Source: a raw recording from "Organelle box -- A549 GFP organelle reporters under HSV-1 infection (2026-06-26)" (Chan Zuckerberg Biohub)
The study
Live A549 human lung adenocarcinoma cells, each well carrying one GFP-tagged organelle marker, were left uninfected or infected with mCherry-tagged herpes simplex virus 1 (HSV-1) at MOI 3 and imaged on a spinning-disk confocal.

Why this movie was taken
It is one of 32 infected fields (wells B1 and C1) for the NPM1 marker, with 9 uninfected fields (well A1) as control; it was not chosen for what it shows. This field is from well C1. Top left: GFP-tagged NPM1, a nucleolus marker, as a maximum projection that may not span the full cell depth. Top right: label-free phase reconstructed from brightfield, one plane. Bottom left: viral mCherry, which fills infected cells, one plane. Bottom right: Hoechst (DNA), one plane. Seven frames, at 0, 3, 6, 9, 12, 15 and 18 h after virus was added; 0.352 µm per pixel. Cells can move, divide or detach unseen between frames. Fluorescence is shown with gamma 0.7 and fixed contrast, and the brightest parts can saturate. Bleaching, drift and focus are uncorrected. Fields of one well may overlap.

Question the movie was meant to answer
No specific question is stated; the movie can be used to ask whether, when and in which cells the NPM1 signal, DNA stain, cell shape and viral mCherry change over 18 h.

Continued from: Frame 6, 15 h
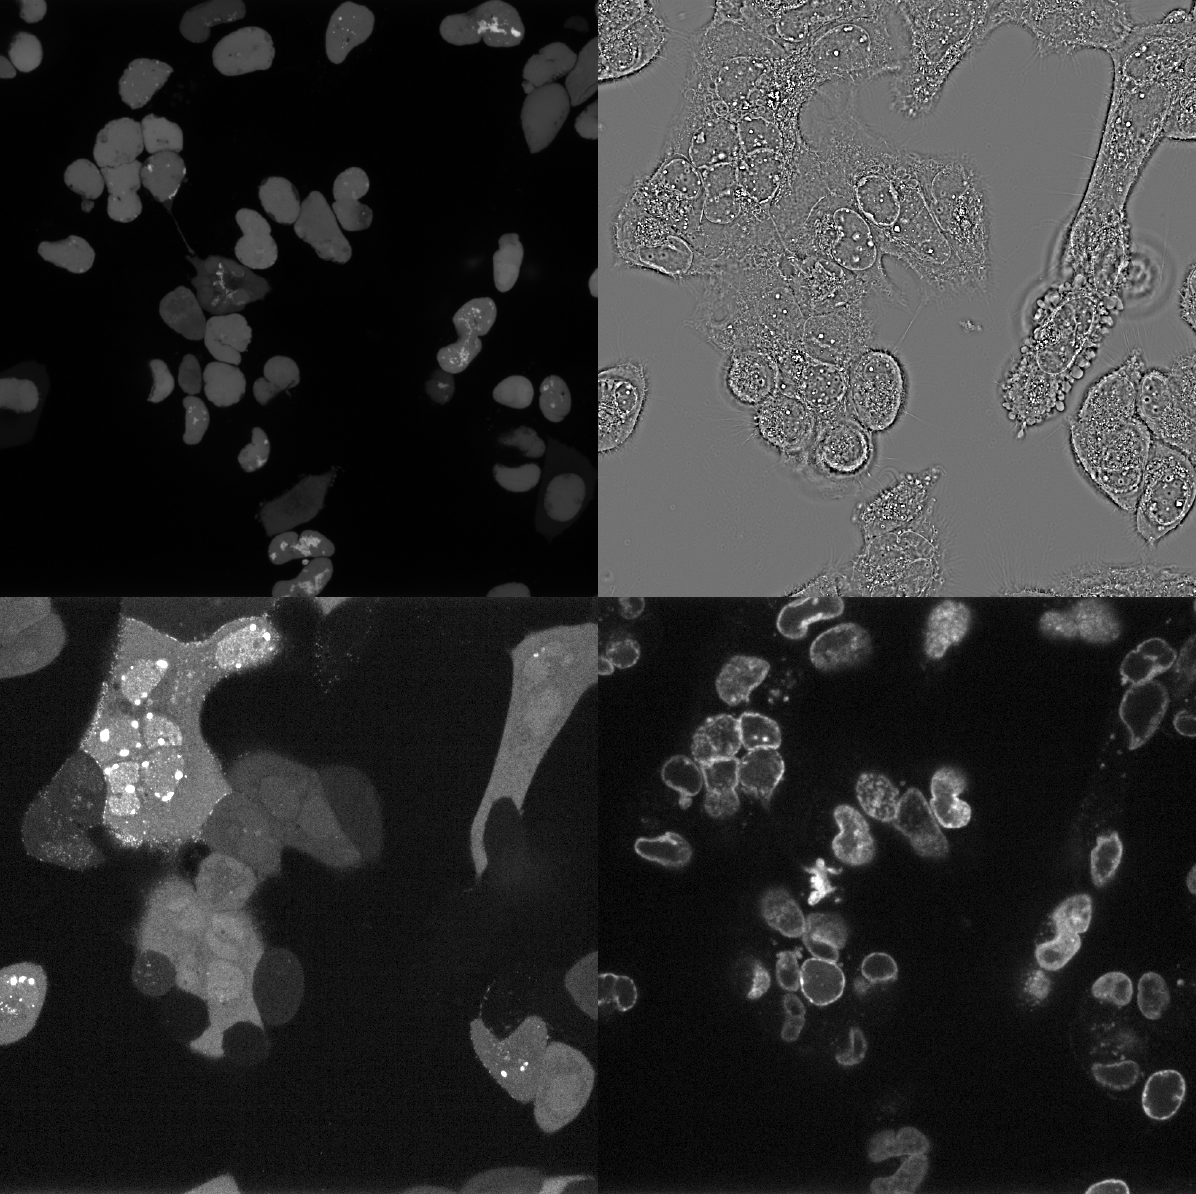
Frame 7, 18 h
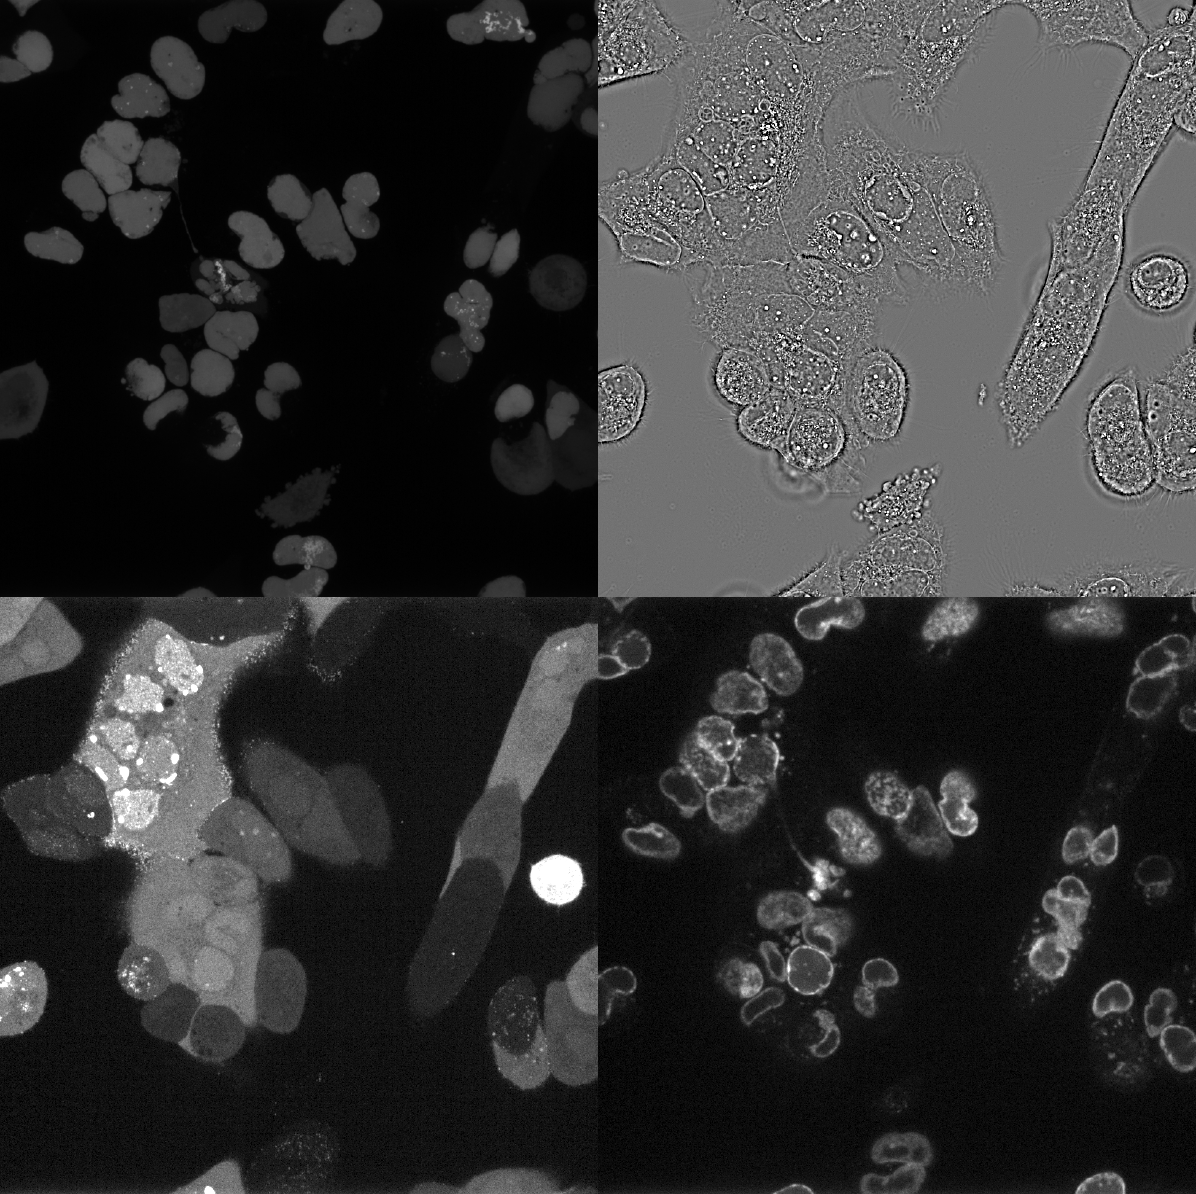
Infection is now reaching the late holdouts. The previously mCherry-negative apposed pair has lost most of its large nucleoli, Hoechst rims have formed, and faint, punctate mCherry overlies the cells. The cell with the bilobed nucleus has stopped blebbing and spread into an elongated shape, with weak mCherry, clearer Hoechst rims and NPM1 reduced to scattered specks, which favours early infection over dying. One nucleus still keeps clear nucleolar strands, and mCherry there has only just risen above background.

In cells further along, NPM1 compartmentalisation is failing. In one of the two cells that gained haze at 15 h, NPM1-GFP is now brighter in the cytoplasm than over the nucleus; in the other they are nearly equal. Both keep Hoechst rims, as expected if the envelope leaks progressively. Beside the second, another cell has whole-cell NPM1 and only weak Hoechst. A rounded, mCherry-saturated cell with whole-cell NPM1 is probably detaching or dying; an out-of-focus rounded body nearby at 12 and 15 h suggests it had already lifted off.

In the multi-lobed bridged cell, NPM1 has largely left the cytoplasm and refilled several lobes around the still-condensed chromatin, suggesting nuclear compartments have re-formed.

The fused group's nuclei have brightened and its edge puncta have thickened into a fringe, perhaps virus retained at the surface. A shrivelled, blebbed cell body without clear mCherry may be dying by another route.

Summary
HSV-1 takes over the nucleus, where it transcribes and replicates its genome; in these A549 cells, chromatin, nucleolus and adhesion all change as viral protein accumulates. At 0 h most nuclei had bright, NPM1-rich nucleoli and no mCherry; a minority had faint nucleoli, as some uninfected cells do. At 3 h about six of some fifty nuclei were nearly uniform for NPM1. By 6 h mCherry was faint in four outlines, and one had hollow-shell Hoechst. At 9 h mCherry was widespread, many infected nuclei had Hoechst rims, and retraction had bared about a quarter of the field. From 12 h mCherry rose sharply and nuclear grains and large bodies formed, while NPM1 became nearly uniform in more nuclei. By 15 h a few infected cells had cytoplasmic NPM1. At 18 h late cells joined in, and about two thirds of nuclei were nearly uniform. Typical nuclear NPM1-GFP had roughly halved, but changed little in uninfected fields; loss, dilution and spreading in depth cannot be separated here. The likely explanation is that growing viral compartments displace chromatin (as in PMC6832731) while nucleolar assembly fails, but neither viral DNA nor ribosomal RNA synthesis was measured.

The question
The movie answers this partly. NPM1 dispersal, Hoechst margination, retraction and mCherry rise mostly in the same cells, clearest at 9–18 h. Three uninfected fields kept nucleoli in nearly all interphase nuclei, stayed mCherry-negative and closed their gaps, supporting an infection link. The late holdouts, without mCherry at 15 h, changed by 18 h as weak mCherry appeared. The order is not fixed: in one elongated outline one nucleus lost NPM1 structure before margination while its neighbour marginated first (9–12 h), and bridged cells kept nucleolar strands despite mCherry (6 h). Diffuse nuclei at 3–6 h mostly lacked mCherry; with almost none in controls, they were probably infected below the reporter's limit. Weaker Hoechst rims depend on focus and also appear in controls, so hollow shells are the safer sign. Three-hour gaps, moving cells and single-plane Hoechst and mCherry limit cell-by-cell timing and proof of cause.

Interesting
1. Several nuclei come to share one mCherry-filled cytoplasm (9–18 h). This suggests virus-driven fusion and perhaps a syncytial strain; division failure could contribute. Fusion would also carry mCherry to nuclei at different stages, perhaps loosening its match with NPM1. Confidence is moderate to high for shared cytoplasm, lower for cause. Mix two differently labelled cell populations, image membranes, and sequence the fusion genes gB, gK, UL20 and UL24; UL24 also disperses NPM1 in other work (PMC3019417).

2. Cytoplasmic NPM1 appears in strongly infected cells while Hoechst rims persist, and in one cell comes to exceed the nuclear signal (15–18 h). The envelope may leak, as HSV-1 is known to dilate nuclear pores (PMC6584977), or import may fail. Confidence is high for redistribution and low for mechanism. Follow an inert nuclear reporter with labelled lamin and pores.

3. A multi-lobed nucleus on a chromatin bridge condensed between 6 and 9 h as NPM1 filled its cell, then NPM1 returned to nuclear lobes by 18 h while chromatin stayed condensed. It may have attempted mitosis and slipped out, or its envelope may have ruptured and resealed. Confidence is high for the sequence, low for cause. Image a mitotic marker and lamin every few minutes.

